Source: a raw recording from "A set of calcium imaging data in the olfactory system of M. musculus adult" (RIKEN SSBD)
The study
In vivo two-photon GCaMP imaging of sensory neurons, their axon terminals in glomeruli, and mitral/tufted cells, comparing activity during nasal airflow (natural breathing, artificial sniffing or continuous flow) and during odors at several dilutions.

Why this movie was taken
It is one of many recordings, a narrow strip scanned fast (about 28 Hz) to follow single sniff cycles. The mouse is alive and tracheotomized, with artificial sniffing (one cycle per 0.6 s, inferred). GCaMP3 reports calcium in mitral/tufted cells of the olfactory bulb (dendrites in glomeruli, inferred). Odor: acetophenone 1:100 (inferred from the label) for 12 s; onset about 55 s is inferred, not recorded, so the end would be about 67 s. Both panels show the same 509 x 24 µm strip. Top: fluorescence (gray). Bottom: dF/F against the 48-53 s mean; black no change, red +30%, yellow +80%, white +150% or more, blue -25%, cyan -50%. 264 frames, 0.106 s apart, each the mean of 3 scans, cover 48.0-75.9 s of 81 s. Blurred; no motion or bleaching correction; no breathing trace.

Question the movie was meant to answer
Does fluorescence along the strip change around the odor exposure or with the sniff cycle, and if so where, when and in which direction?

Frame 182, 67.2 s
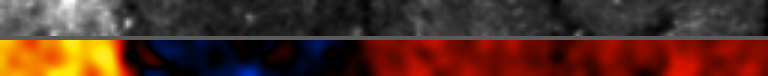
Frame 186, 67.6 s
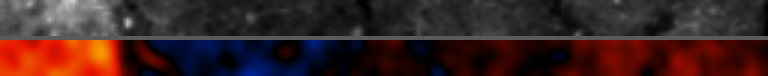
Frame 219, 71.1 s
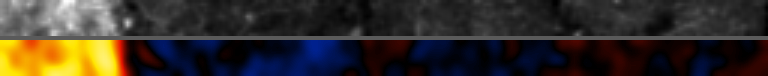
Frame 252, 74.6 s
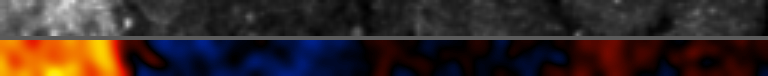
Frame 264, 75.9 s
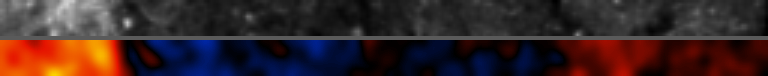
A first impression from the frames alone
Sniff-paced activity outlasts the inferred odor end by more than 8 s in one glomerulus only. Seen: after 68.0 s the first glomerulus keeps 0.6 s cycles, with peaks waning from about +85% to about +45% by 75.9 s, while the second group is a few percent below rest with only a roughly 1.5% sniff-rate swing. Known: GCaMP3 decay is far too fast to explain seconds of signal, and the cycles require renewed drive. Inference: residual acetophenone on high-affinity receptors is the simplest reading. A more interesting alternative is that odor leaves this glomerulus temporarily more sensitive to airflow alone, so ordinary mechanical drive becomes strong for seconds.

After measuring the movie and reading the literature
One glomerulus answers sniffs after odor ends
In 4 of 4 repeats in one mouse brain field, one knot of smell wiring (a glomerulus) responds weakly or not at all to the first sniff after a 12-second smell, then answers each later sniff for the 7.6 to 8.7 seconds left on film, while a neighbor stops within about a second; leftover odor is the simplest cause, but this was not tested.

What cannot be settled comes first: no odor, flow or breathing trace exists, so the cause is untested, and all four movies are the same field, odor and concentration.

A glomerulus collects input from one receptor type. In 4 of 4 trials one of five regions in this strip, G1, does not stop when the inferred 12 s odor ends. In the main movie its peaks wane from +86% to +46%, paced at about 1.66 Hz, while G3 falls slightly below rest with a 1.4% ripple. Where odor arrived 1 s later, the tail moved with it. The films end 7.6-8.7 s after the odor, before the tail does. G4 and G5 also stay mildly raised, so 'one glomerulus only' applies to the sniff-paced part.

The tail is not a smooth continuation. In 4 of 4 the first sniff after odor gives no visible rise and the next a large one. I first read this as silence and overshoot. Correcting for indicator decay narrows it: at tau 0.6 s the drive per sniff is 78-96 in late odor, 6-18 in the first sniff after, then 60-67 and 73-84. So there is a weak or absent response and a recovery, but no overshoot; whether the first sniff is truly silent depends on the assumed tau. Fluorescence falls with tau 0.58-0.73 s and then climbs again, which rules out slow GCaMP3 decay. Averaging and blur cannot make an 8 s tail.

Leftover acetophenone on a sensitive receptor is the simplest drive (inference, about 60%). Washout alone predicts a steady fall; the weak first sniff needs recovery from adaptation or inhibition, or a valve or flow event, and these are about equally likely.

The airflow-sensitivity alternative is only weakened. G1's timing relative to G3 after odor differs from odor timing in 4 of 4. It is earlier than G1's own airflow timing by point estimate in 4 of 4, with ranges that separate in only 2 of 4. In its favor, G1's sniff-rate amplitude is 8-10 times its pre-odor value in 4 of 4.

Nearest opened paper: PMC8059884, with glutamate signals returning slowly to baseline after odor in some glomeruli. What remains is the weak first sniff and the intermediate timing. The likely source paper and the 'afterimage' paper could not be read and may contain the tail.

Deciding tests: odor and flow measured at the nostril, dilutions, terminal imaging, and a sniffing pause after odor.

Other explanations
1. Odor raises this glomerulus's response to airflow alone (the reader's alternative): about 12%. For: G1's sniff-rate amplitude is 8-10 times its pre-odor value in 4 of 4, while G3 changes little and G2 falls. Against: timing earlier than G1's own airflow cycle, clear in only 2 of 4. Weakened, not excluded: the pre-odor ripple is only 1.3-1.8% and network gain could shift timing.
2. Bulb-intrinsic persistent discharge or afterimage: about 15%. For: single glomerulus, lasts seconds, repeatable. Nothing measured speaks against it; terminal imaging is needed.
3. Delivery event (clean flush then returning odor, flow change, skipped pump stroke): about 40% as cause of the low first sniff, under 10% for the whole tail. Identical timing in 4 trials suits a valve. Untested.
4. Slow GCaMP3 decay: rejected; fluorescence falls with tau 0.6-0.7 s and then rises again.
5. Motion, saturation, splicing: see tried_and_rejected; none accounts for a tail confined to G1.

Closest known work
Nearest opened: PMC8059884 (passages read). Same: glutamate signals on mitral/tufted dendrites include 'prolonged increases that returned slowly to baseline after odorant offset', differing by glomerulus. Left as new: the weak first sniff followed by stronger ones, and sniff timing between odor and airflow, in one glomerulus.

Others opened in passages:
- PMC6768483: post-odor responses in lateral-bulb glomeruli traced to vacuum and pressure, absent in dorsal bulb; terminals, no sniff-paced tail described there.
- PMC3578271: OFF cells among juxtaglomerular neurons.
- PMC9352350: an acetophenone-tuned glomerulus listed at 1E-11; sensitivity, not persistence.
- PMC6397952: ON/OFF coding of concentration change per sniff.
- PMC12506969: summarizes that odors shift the phase of airflow-driven cycles.
- PMC3610170: offset responses in awake mice can follow sniff bursts; sniffing here is artificial (inferred).

Not readable, known by title only: PMC3761593 (Patterson 2013, odor representations 'persist as an odor afterimage') and Matsumoto 2009, 'Odor-induced persistent discharge of mitral cells' (reference list). Either may already describe the tail.

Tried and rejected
Overshoot after odor: my own earlier reading, withdrawn after deconvolution. 'Exactly one silent sniff': narrowed to weak or absent, since the answer depends on tau. Phase lying between odor and airflow: ranges separate from airflow in 2 of 4 only. Absolute phase depends on the assumed sniff frequency (1.660-1.670 Hz moves G1 after-minus-odor from 17 to 49 degrees, and G3 after-minus-before from -54 to +53), so the G1-G3 difference was used.

Artefacts:
- Motion: a reference spot moved about 0.6 px along y and 0.45 px along x between baseline and odor, but 0.2 px or less from odor to post-odor (main and FOV2_4). The spot sits beside G1, so the baseline-to-odor shift may be partly G1 light.
- Repeated frames: none in the two movies tested.
- Saturation: up to 0.45% of gray G1 pixels; G1's color mean reaches 138-140% of a 150% ceiling early in odor, so early odor is compressed; late odor and tail are lower.
- Processing: 0.106 s averaging and 4 µm blur cannot create 8 s of signal or a 0.6 s gap, but limit phase precision. Offset not subtracted shrinks color dF/F; gray agrees. The excerpt hides the end of the tail.
- Odor build-up across trials: G1 gray baseline 56.0-57.8, no clear rise; per-file display scaling not ruled out.

